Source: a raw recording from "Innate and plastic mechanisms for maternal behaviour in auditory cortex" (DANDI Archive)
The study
Mouse pups away from the nest emit ultrasonic distress calls, and virgin females can come to retrieve them while co-housed with a mother and litter. The authors imaged excitatory or inhibitory neurons in the auditory cortex of female mice during tones, pup calls and tempo-morphed calls, to ask how much of the cortex's sensitivity to calls is innate and how experience and oxytocin shape it.

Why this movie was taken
Mouse NV32 (C57BL/6), a virgin tested for retrieval every 12 hours, was imaged as a naive baseline, at first retrieval, and 24 and 48 h later. This is the 24 h session. Prototypical calls (the most common interval between syllables) and non-prototypical calls were played; the session name lists j1a, j8a and j3a, of which j8a is prototypical. Sound times are not stored. Two-photon imaging in vivo of a calcium indicator (type not recorded) in excitatory neurons; a cell brightens as calcium rises with firing. One grey panel, 3.9 frames per second, 58.62 s taken from a longer recording (raw frames 643-876 of 1220). A five-frame running mean (1.3 s) and spatial smoothing blur brief events; remaining fine flicker is photon noise. No motion or bleaching correction; fixed contrast; scale not recorded; the view may be rotated or mirrored.

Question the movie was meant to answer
Do excitatory neurons change in brightness during the recording, and if so which ones, when, and together or separately?

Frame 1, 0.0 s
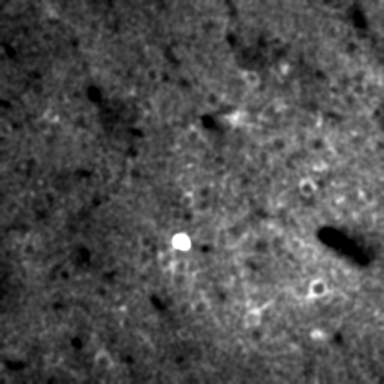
These are excitatory neurons of the auditory cortex in a virgin mouse one day after she first retrieved pups, embedded in a felt of dendrites and axons. When a neuron fires, voltage-gated channels admit calcium and the indicator brightens; calcium then takes longer to clear than the spikes that raised it, so short bursts appear as slower swells. In awake rat auditory cortex, a sound typically drives strong firing in fewer than 5% of neurons at any instant (PMC2214813), so silence in most cells is expected. The experiment asks whether these cells respond to pup calls, and whether the rhythm of the syllables matters.

At this moment most cell bodies look quiet, their somata barely standing out from, or darker than, the diffusely glowing neuropil. A few show a bright cytoplasmic ring around a dark nucleus, the usual look of an indicator kept out of the nucleus; one, below the large vessel, also seems to give off short processes. Their brightness could be higher expression or recent firing, which one frame cannot separate. One compact body in the lower centre is filled and saturated: it may be holding calcium from a strong burst, or be an overexpressing or unhealthy cell, and one frame cannot decide. Clipping would hide any further rise. Blood vessels, which lack indicator, form the large dark elongated and round gaps.

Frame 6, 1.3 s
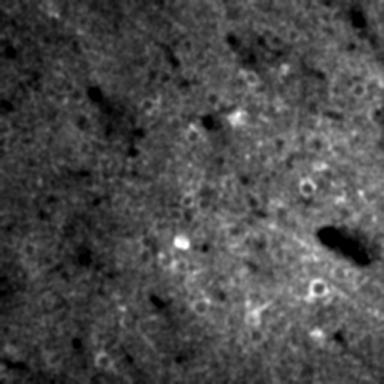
The compact saturated neuron beside the small mid-field vessel is probably starting to clear calcium after a burst. Its soma stays saturated to about 1.0 s, then shrinks and begins to dim by 1.3 s, so its signal is not a fixed property of the cell. This weakens the idea of a permanently filled, unhealthy neuron. Pumps and buffers lowering calcium would give such a fall, which the running mean makes look more gradual than it is.

The tissue itself is nearly still: cell bodies and vessels keep their places to within a tiny fraction of a soma's width, so gross movement does not explain the dimming, although a single plane cannot exclude a very small change in depth. A pair of small bright spots farther left fades over the same second, perhaps the end of a separate dendritic or local transient. Several quiet somata look a little crisper, which is within the photon noise and is not evidence of calcium entry. The two brightest ringed neurons stay nearly constant, and no coordinated rise marks a population response to sound.

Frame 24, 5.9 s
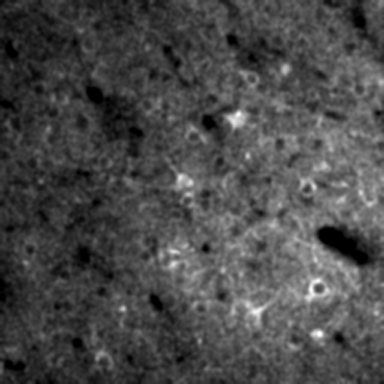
The compact neuron by the small mid-field vessel probably fires a second burst: it dims to 2.0 s, returns to saturation near 3.6 s, then falls almost to neuropil level by 5.9 s. Neighbouring rings and the adjoining vessel hold steady and the tissue hardly moves, so calcium entry followed by clearance explains the swing better than tissue rocking in depth. A healthy, intermittently active cell now looks more likely than an overexpressing one.

A cell farther left gives a transient of its own: it roughly doubles in brightness by about 3 to 3.6 s and is back at baseline by 6 s. Its peak nearly coincides with that of the compact neuron, but two cells rising once is weak evidence for a shared drive. A small spot in the lower centre also flashes near 5 s. By 5.9 s another neuron above the compact body shows a bright soma and a thin dendrite, while the ring just below it changes little, so calcium entry has probably begun there. The two brightest ringed neurons stay nearly steady, with no joint population response.

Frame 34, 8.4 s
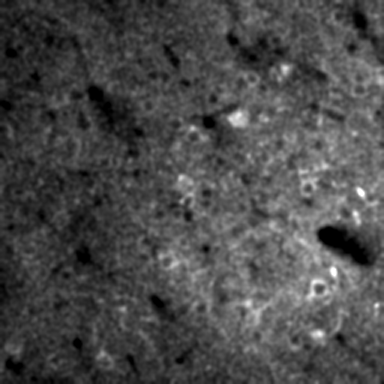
The excitatory neuron that was starting to brighten at 5.9 s now gives the clearest case of firing so far. Its soma saturates by 6.4 s and stays saturated to about 7.4 s, with thin dendrites visible, while the ringed cell just below it, other rings and nearby vessels barely change. Such a selective rise fits a spike burst admitting calcium.

Bright spots just below where the compact body had been, and a curved process above the large vessel, brighten over the same second, so they may belong to this neuron's arbor or to cells driven with it. All have faded by about 8.4 s. The tissue slides sideways by about one-twentieth of a soma's width near 7.7 s, too little to remove a cell body from view, so calcium clearance is the main cause of the decline.

By 8.4 s several compact spots flare in a rough line beside the large vessel, the two brightest lying above the vessel and just above the brightest ringed neuron. They are probably dendrite segments, perhaps from one active neuron, since they rise together within half a second. Most somata stay quiet: activity is sparse, without a population-wide response.

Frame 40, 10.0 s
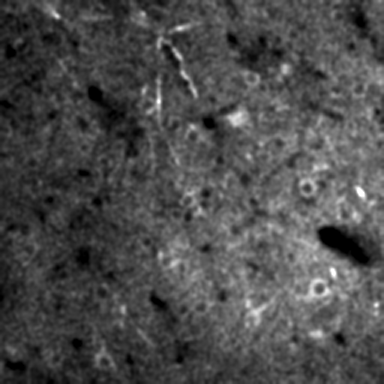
A set of thin dendrites in the upper-left tissue probably fills with calcium here, most simply the arbor of one excitatory neuron whose soma lies outside the imaged plane. From 9.5 s to 10.0 s a wavy process along a capillary, a short branch at its upper end, a straighter process to its left and a few spots toward the tissue edge all brighten together, while nearby ringed somata barely change. Backpropagating spikes could raise calcium throughout such an arbor; in layer 5 neurons of mouse visual cortex, apical tuft transients are mostly widespread and highly correlated (PMC6974354). Shared origin here is still a guess. The surrounding rings keep their places and the capillary stays dark, so tissue movement is the weaker rival, though a thin process can enter the plane with a small depth change.

Below the large vessel, a curved process brightens at 9.0 to 9.2 s and fades by about 10 s, in step with the two bright spots above it in the same tissue, supporting the idea that these spots are dendritic. The two groups peak about a second apart, and most somata stay quiet, so there is no population-wide response.

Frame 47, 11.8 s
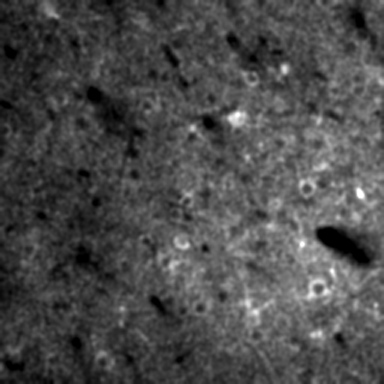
The dendrites in the upper-left tissue are probably clearing the calcium that filled them. They peak between 10.2 and 10.5 s, then dim together through 11.3 s and are close to background by 11.8 s. This rise and graded loss, with a decay of roughly half a second after allowing for the running mean, suits thin dendrites, which clear calcium faster than somata. The capillary beside them looks the same as the processes go, which argues against the tissue simply leaving the plane, though a small depth change could add to the fade.

The lower-centre neuron beside the small round vessel shows a modest ring-shaped rise that peaks near 11.3 s and is already weakening by 11.8 s, probably a small calcium transient in the compact cell that was saturated at the start. The two spots near the large vessel remain bright throughout, dimmer than at 9 s but outlasting the upper-left dendrites, so these groups follow separate time courses. The brightest ringed neurons barely change, and no population-wide response appears.

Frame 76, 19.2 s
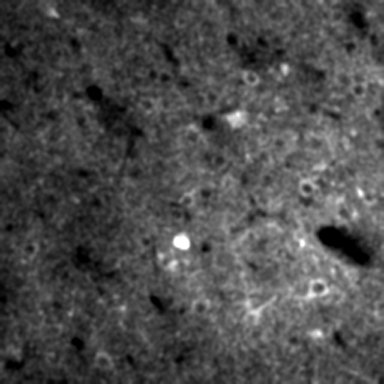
One excitatory neuron in the lower centre, beside a small round vessel, probably fires a strong spike burst near the end of this interval. Its ring is faint at 13.1 s, brightens moderately by 15.1 to 15.4 s and is weak again at 16.6 and 17.9 s. The whole soma is then saturated by 19.2 s, hiding the dark nucleus and the true peak. A small calcium transient followed by a much larger one would look like this, with calcium cleared in between. Its place identifies it as the compact cell that was saturated in the opening seconds.

The adjacent vessel keeps its profile and the spots just below the soma hardly change, so movement is a poor explanation for the large rise. The brain does sway sideways about every 3 s here, by at most about one-twentieth of a soma's width, and a small spot left of the large vessel brightens near several of these swings. The largest swing falls near 15 s, so the smaller rise of the lower-centre neuron is less secure.

The compact body in the upper centre dips slightly near 14.6 s and recovers, while the brightest ringed neuron and a branched process nearby persist. The activity therefore looks individual rather than population-wide, and without sound times it cannot be tied to a call.

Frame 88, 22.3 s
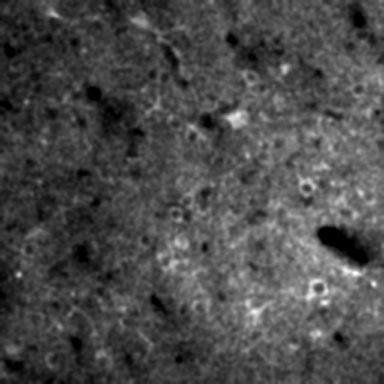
The lower-centre neuron is probably clearing calcium after its burst. Its soma stays saturated through 19.7 s, then shrinks and dims through 20.2 and 20.7 s. By 21.2 s it is a ring around a dark nucleus, and by 22.3 s the ring is only faint. This graded loss over about 2 to 3 s, while the neighbouring round vessel and the brightest ringed neurons hold steady, supports the spike burst inferred at 19.2 s. Clipping hides when the decline really began.

The wavy process along the upper-left capillary returns, faintly at 20.7 s and clearly with its branches by 21.2 to 21.8 s, then weakens. The same dendrites have probably taken up calcium again, less strongly than near 10 s: their outline recurs, with a small body at the upper end now brighter, while the capillary and surrounding rings look as they did just before. A small change of depth is not excluded for such thin processes. A ring beside the central rings also rises modestly by 22.3 s, perhaps a small transient of its own, and spots below the large vessel appear from about 22 s. No population-wide response accompanies any of this.

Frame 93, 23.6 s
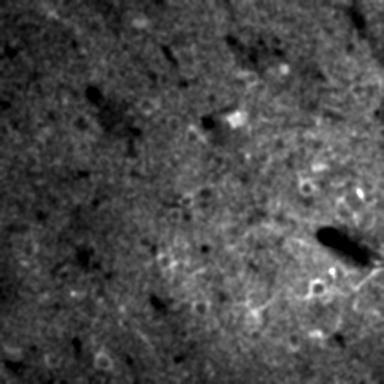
Two neuronal processes near the large vessel, one above it and one just above the brightest ringed neuron, are probably taking up calcium together. Both are near baseline at 23.0 s and bright at 23.6 s, rising in step. The same pair flared together at 8.4 to 9.2 s, which suggests dendrites of one neuron or of two neurons driven together. The large vessel and the rings beside the spots keep their shape, so calcium entry explains the pair better than a change of depth.

Other processes change on their own schedules. The bright segment along the large vessel's lower edge, prominent near 22.5 s, fades by 23.5 s as a straight process begins to emerge from the vessel's lower end. The wavy upper-left process has gone by about 23 s, and the ring beside the central rings, which had risen modestly by 22.8 s, is weaker by 23.6 s. The brain is starting another small sideways swing, so movement may help bring the straight process into view. The compact body in the upper centre and the brightest ringed neurons stay bright, with no population-wide rise.

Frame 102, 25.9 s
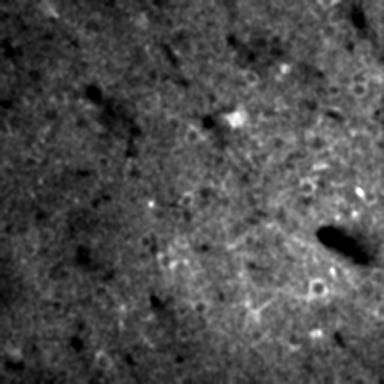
The paired processes near the large vessel probably hold and then begin to clear a large calcium load. The spots above the vessel and just above the brightest ringed neuron stay saturated through 25.1 s and have begun to dim by 25.9 s, nearly in step. Their plateau lasts longer than the 1.3 s running mean would give a single brief event, so calcium entry was sustained or repeated.

The straight process at the vessel's lower end is strongest from 24.1 to 24.6 s, together with thin processes along the vessel's upper side and a curved one below. All have weakened sharply by 25.1 s and are nearly gone by 25.6 s. A brief burst shared by these processes would look like this, but the peak also falls on one of the brain's small sideways swings, so a movement of thin processes through the plane remains possible. The pair, which outlasts the swing, needs another cause.

A small spot left of the central rings stands out at 25.9 s, too late to interpret. The compact body in the upper centre is slightly brighter, and the brightest ringed neuron holds steady, with no population-wide response.

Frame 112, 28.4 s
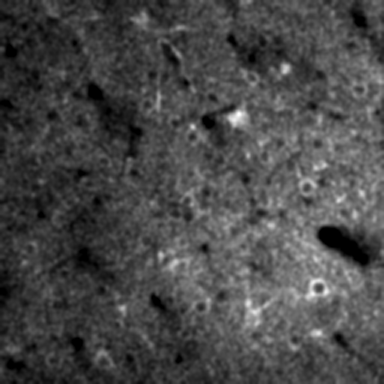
The brightest ringed neuron, below the large vessel, probably gives a small calcium transient here. Its ring, steady until now, brightens by about a tenth from 26.4 to 27.4 s and is back near its former level by 27.9 s, while the vessel and the spot below it keep their appearance. A few spikes could do this, which would make it a responsive cell rather than one whose brightness is fixed.

A small neuronal process left of the central rings rises over the same period. Its spot, just visible at 25.9 s, is brightest at 26.4 to 26.6 s, weaker by 27.1 s and much dimmer by 27.9 s, while nearby rings change little. Spikes spreading into a dendrite, or local synaptic input, could admit calcium this way. The spots above the large vessel and above the brightest ringed neuron meanwhile fade gradually to baseline by about 28 s, as calcium clearance would produce.

By 28.4 s the wavy upper-left process and its straight neighbour brighten a third time, now faintly. Repeated weak calcium entry into the same dendrites is the likelier reading, with a slight depth change the rival. No population-wide response appears.

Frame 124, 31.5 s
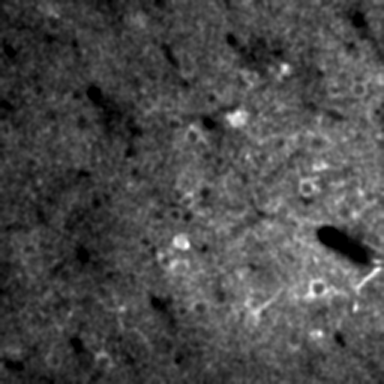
One excitatory neuron in the lower centre probably fires another strong spike burst, and its place beside the small round vessel, above the same spots, suggests it is the cell that burst at 19.2 s and was saturated in the opening seconds. A faint ring appears at 29.4 s, the soma is bright by 29.9 s and saturated at 30.5 s, and it dims by 31.5 s as calcium begins to clear. The small vessel and the spots below barely change, so movement is unlikely to explain the rise. This neuron is intermittently active, with strong and weak transients at uneven intervals, but without sound times these could be call-driven or spontaneous.

The wavy upper-left process fades by 29.9 s, well before this soma peaks, so the two are not active together. The straight process near the large vessel returns faintly at 31.0 s and brightly by 31.5 s. It again follows a small sideways swing of the brain, so movement may help expose it, though dendritic calcium entry could explain the brightness. The compact body in the upper centre and the brightest ringed neurons stay bright, with no population-wide response.

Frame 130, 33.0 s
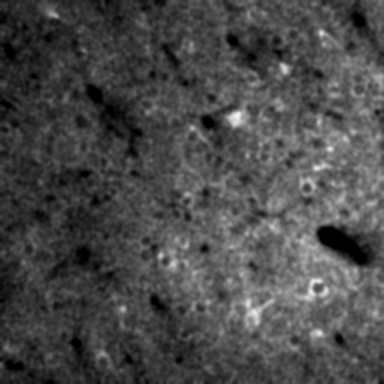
The lower-centre neuron probably finishes clearing calcium from its latest strong burst. Its soma dims from 31.5 to 31.7 s and continues downward until only a faint ring remains by 33.0 s. Neighbouring rings and the small vessel keep their places, so the whole decline fits clearance, at about the pace seen after its earlier burst.

The straight process near the large vessel and the spot below it peak together near 31.7 s, then fade and are gone by 33.0 s. Brief calcium entry into one branching dendrite would make the two parts rise and fall in step, although a thin process could also slip out of the plane with a slight movement. The rest of the tissue shows no general change at this time, which argues against a shift of the whole plane. A thin process emerges in the upper-right tissue by 33.0 s, apparently on its own schedule. The branched process left of the brightest ringed neuron brightens only slightly at its base. The brightest ringed neuron holds steady, with no population-wide response.

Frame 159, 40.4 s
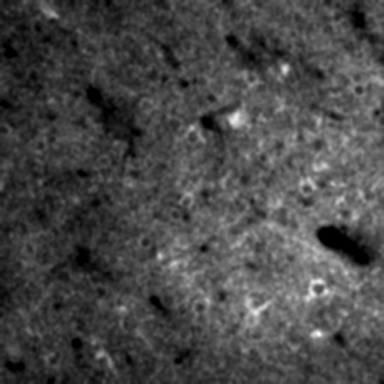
Two neuronal processes, one above the large vessel and one just above the brightest ringed neuron, probably take up calcium together a third time, after the episodes near 9 and 24 s. Both are close to baseline at 33.3 s and saturated at 34.3 s, with a fainter spot between the upper one and the vessel. By 35.6 s the lower is gone and only a small remnant of the upper persists, to about 37.5 s. This time the straight process beside the vessel is nearly absent, so the pair does not depend on it. The vessel and nearby rings barely change, which favours calcium entry, perhaps in dendrites of one neuron, though a shared parent cell is a guess.

After that the tissue is quiet apart from small local events. A small cell beside the upper-left capillary gains a ring that roughly doubles in brightness by 37.9 s and fades over about 2 s, probably a transient of its own. The lower-centre neuron shows no further burst here, and the branched process changes little. By 40.4 s the vessel beside the upper-centre compact body shows a longer, branching profile, a hint of slight movement. No population-wide response appears.

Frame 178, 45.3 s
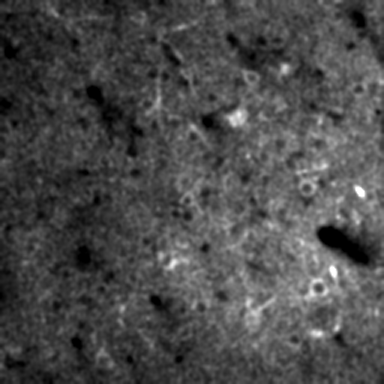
Two neuronal processes, one above the large vessel and one just above the brightest ringed neuron, probably take up calcium together for a fourth time. The upper spot is weak and the lower absent at 44.5 s, yet both are saturated by 45.3 s. Their strong episodes begin near 8.4, 23.6, 33.9 and 44.9 s, at intervals of about 15, 10 and 11 s, so they recur without a fixed rhythm; sound or spontaneous activity could set the spacing. The wavy upper-left process glows faintly at the same time, but it was present at 28.4 s without this pair, so the two groups are not simply exposed together.

The lower-centre neuron, quiet since 33 s, shows a modest ring that peaks near 43.3 s and weakens by 43.8 s, probably a smaller calcium rise. The straight process by the large vessel flares near 41.5 s and is faint by 43 s, this time without the sideways swing that accompanied some earlier appearances, so movement cannot be its only cause. The brightest ringed neuron holds steady, with no population-wide response.

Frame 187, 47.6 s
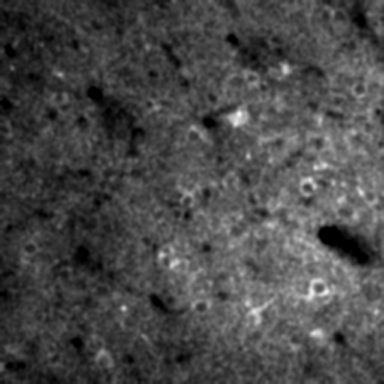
The paired neuronal processes near the large vessel probably begin clearing calcium after their fourth bright episode. Both spots stay saturated to about 46.1 s. The one above the brightest ringed neuron then shrinks by 46.6 s and is nearly gone by 47.1 s; the one above the vessel lasts longer and leaves a small remnant at 47.6 s. The lower spot also faded first after 34.3 s, so the repeated order fits two linked dendrites with different calcium loads or different rates of clearance.

The large vessel and surrounding rings look the same before and after, so the loss is not a general change of plane, though these processes are thin enough for a slight depth change to contribute. The curved process below the vessel brightens and fades with the pair, as it did near 9 and 24 s, which suggests that it belongs to the same active arbor. The wavy upper-left process disappears by about 46.6 s, while the straight process at the vessel's lower end brightens weakly and is lost by about 47.1 s. No soma shows a saturating burst, and there is no population-wide response.

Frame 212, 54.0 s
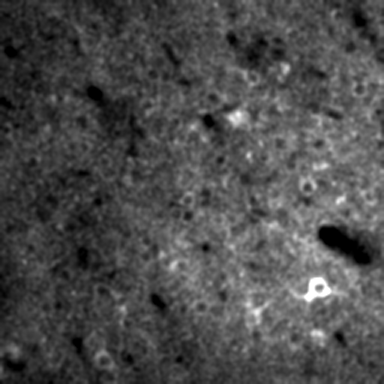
The excitatory neuron below the large vessel, the brightest ring so far and nearly constant apart from a slight rise near 26.6 s, probably fires a strong spike burst. Its ring changes little through 52.5 s, is slightly brighter at 53.0 s, and by 54.0 s the cytoplasm is saturated and the processes on either side of the soma glow. The nucleus stays dark, as expected if the indicator is excluded from it. Because the large vessel and the spot below the soma barely change, calcium entry explains this better than movement. Its earlier steady ring therefore probably reflected resting indicator level rather than sustained firing.

A small cell beside the central rings gives a transient of its own about a second earlier: a dark disc at 50.7 s, it shows a faint ring at 51.5 s, is bright at 52.0 to 52.5 s, weak at 53.0 s and back at baseline by 54.0 s. The same cell rose more weakly near 22.8 s. The straight process near the large vessel also appears faintly at 52.0 s. Another spot above the vessel, nearer to it than the former pair, begins to brighten by 54.0 s, while both members of the pair stay quiet. The two somatic events are separate, with no population-wide response.

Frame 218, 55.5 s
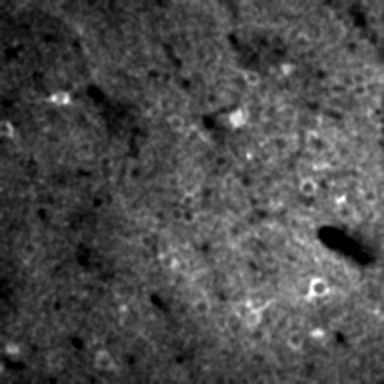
The excitatory neuron below the large vessel is probably clearing calcium after its burst. Its saturated cytoplasm thins and dims steadily from 54.3 s, and by 55.5 s the nucleus is a wide dark disc inside a still-bright ring, while its side processes sink into the neuropil. The large vessel keeps its profile and the spot below the soma does not dim, so clearance fits better than loss of focus.

Another neuron, left of the upper-left vessel, has probably begun firing. It is inconspicuous at 54.8 s, faint at 55.0 s and bright on both sides of its nucleus by 55.5 s, with a short process. A second profile near the tissue edge brightens alongside it, so two neighbours may be active together, or a small depth change may have helped expose both; the dark vessel between them and the large vessel stays in place.

The spot just above the large vessel peaks around 54.8 to 55.0 s and is dimming by 55.5 s. It is a different process from the pair that brightened repeatedly, both of which remain quiet, so it says nothing about whether that pair shares a neuron. No population-wide response appears.

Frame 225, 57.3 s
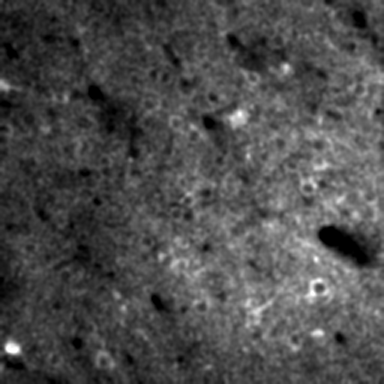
The neuron left of the upper-left vessel probably gave a brief burst and is now clearing calcium. Its soma is brightest near 56.1 s, dimmer by 56.4 s and mostly faded by 56.8 s, then lingers as a faint version of the same two-sided outline it had before the rise. A cell that brightens and dims without changing shape fits calcium better than passage through the plane. The profile at the tissue edge peaks within a quarter-second and fades with it, and a further process along the edge brightens by 56.8 s and persists, so neighbouring elements are active at nearly the same time. A small depth change could still add to these local changes.

A compact body in the lower-left tissue, probably a soma, is also firing. It rises modestly from about 54 s, dips by 56.5 s, then is bright at 57.1 s and saturated at 57.3 s, while the dark vessel just below keeps its profile. Calcium entry is the better explanation, but its decay is not yet seen. The neuron below the large vessel keeps its ring, now near its resting level, and no population-wide response appears.

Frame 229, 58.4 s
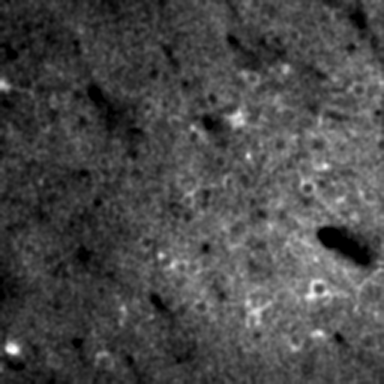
The compact body in the lower-left tissue probably holds most of the calcium from its recent rise. It stays saturated through 58.1 s and is only slightly smaller and dimmer at 58.4 s, above an unchanged vessel. A smaller rise in the same body preceded this one, and a bright process at the tissue edge, which rose near 56.8 s, is still bright, so activity in this part of the tissue is not confined to one moment. The clip ends before enough decay is seen to confirm the time course.

The brain slides slightly sideways at the end, by less than one-twentieth of a soma's width. By 58.4 s the straight, branching process at the large vessel's lower end returns as this movement begins, so it may be partly exposed by it, and the spot below the large vessel weakens from about 57.9 s. The neuron below that vessel is back at its resting ring, as late clearance predicts.

No population-wide response appears. Across the clip, the convincing somatic rises came from a few cells, mostly at separate times, and without sound times they cannot be assigned to calls.

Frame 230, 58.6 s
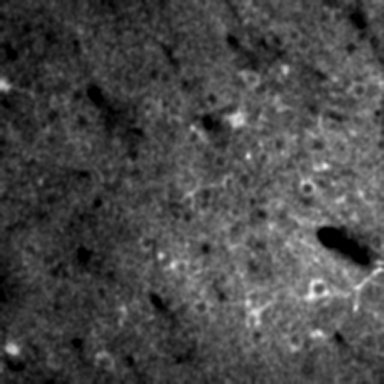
The branching process at the large vessel's lower end probably combines calcium entry with a small movement of the brain. Its shaft, fork and swollen lower tip all brighten sharply in one frame, while a thin process near the centre of the tissue and another in the upper-right tissue are also visible. The brain is sliding slightly sideways at this moment, and this process brightened during some earlier swings too, though not all, so movement may bring more of it into the plane. Calcium entry into one dendrite would also light all its parts together. The side process of the neuron below the vessel seems to reach toward the fork, but that neuron's ring holds at its resting level, so a shared cell is only a guess.

The compact body in the lower-left tissue is clearly dimmer and smaller, above an unchanged vessel. Calcium clearance has probably begun; the sideways slide is far smaller than the body, so it cannot account for the loss by itself, but the end of the clip prevents confirmation. Most somata remain quiet, with no population-wide response.

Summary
Excitatory cells in auditory cortex admit calcium when they spike, and the indicator dims as calcium is cleared. Here a few neurons and dendrites were active, mostly at separate times, while most cells stayed quiet. A compact body in the upper centre stayed bright throughout. The body saturated at 0.0 s, beside the small round vessel below the centre, is the most active neuron: it rose again at 3.6, 19.2 and 30.5 s, more weakly near 15.1 s, and slightly near 11.3, 25.3 and 43.3 s. A central neuron saturated at 6.4 to 7.4 s. The neuron below the large vessel rose slightly near 26.6 s and saturated near 54 s, then cleared to its ring. Small cells gave transients near 3.6, 37.9 and 52.5 s, and cells in the left tissue rose near 56.1 and 57.3 s. The brain swayed sideways by no more than about one-twentieth of a soma's width, and cell bodies and vessels otherwise kept their places, so most flares of thin processes are probably calcium, with slight depth changes a rival for the thinnest.

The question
Yes, some excitatory neurons change brightness, mostly separately. The best evidence is the neuron beside the small round vessel, the central neuron and the neuron below the large vessel, because nearby vessels and rings barely changed during those rises. The upper-left cell (55.0 to 56.8 s), which brightened with a neighbour at the tissue edge, and the lower-left body (57.1 to 58.6 s) are less secure. Two processes near the large vessel rose together four times, near 8.4, 23.6, 33.9 and 44.9 s, and a wavy upper-left arbor flared near 10.4, 21.8, 28.9 and 45.3 s. No frame shows a population-wide rise. Whether calls, or their tempo, drove any event cannot be answered without sound times, and clipping prevents reliable amplitudes.

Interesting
1. The paired processes rise and fall almost in step, at uneven intervals of about 15, 10 and 11 s, and their brightness does not follow the sideways movement. They may be dendrites of one neuron: in layer 5 neurons of mouse visual cortex, tuft transients are mostly widespread and correlated (PMC6974354). Confidence in calcium entry is moderate to high, in one parent cell low. Test it by tracing the processes in a depth stack and aligning the full recording to sound logs.

2. The neuron below the large vessel keeps a bright ring for 52 s with only one slight rise before its strong burst, so resting brightness probably reflects indicator level rather than firing. Confidence is moderate. Pairing imaging with cell-attached recording, or a calcium-insensitive co-label, would test it.

3. Between about 9 and 27 s the brain sways about every 3 s, and the straight process near the large vessel and a small spot beside it tend to brighten with such movement, whereas the pair, the wavy arbor and the bursting somata do not. Movement therefore probably affects some thin processes but not the main events. Confidence is moderate, and low for the cause, which could be breathing, licking or posture. Filling vessels with dye allows depth to be measured frame by frame (PMC7318612), and body video would help.

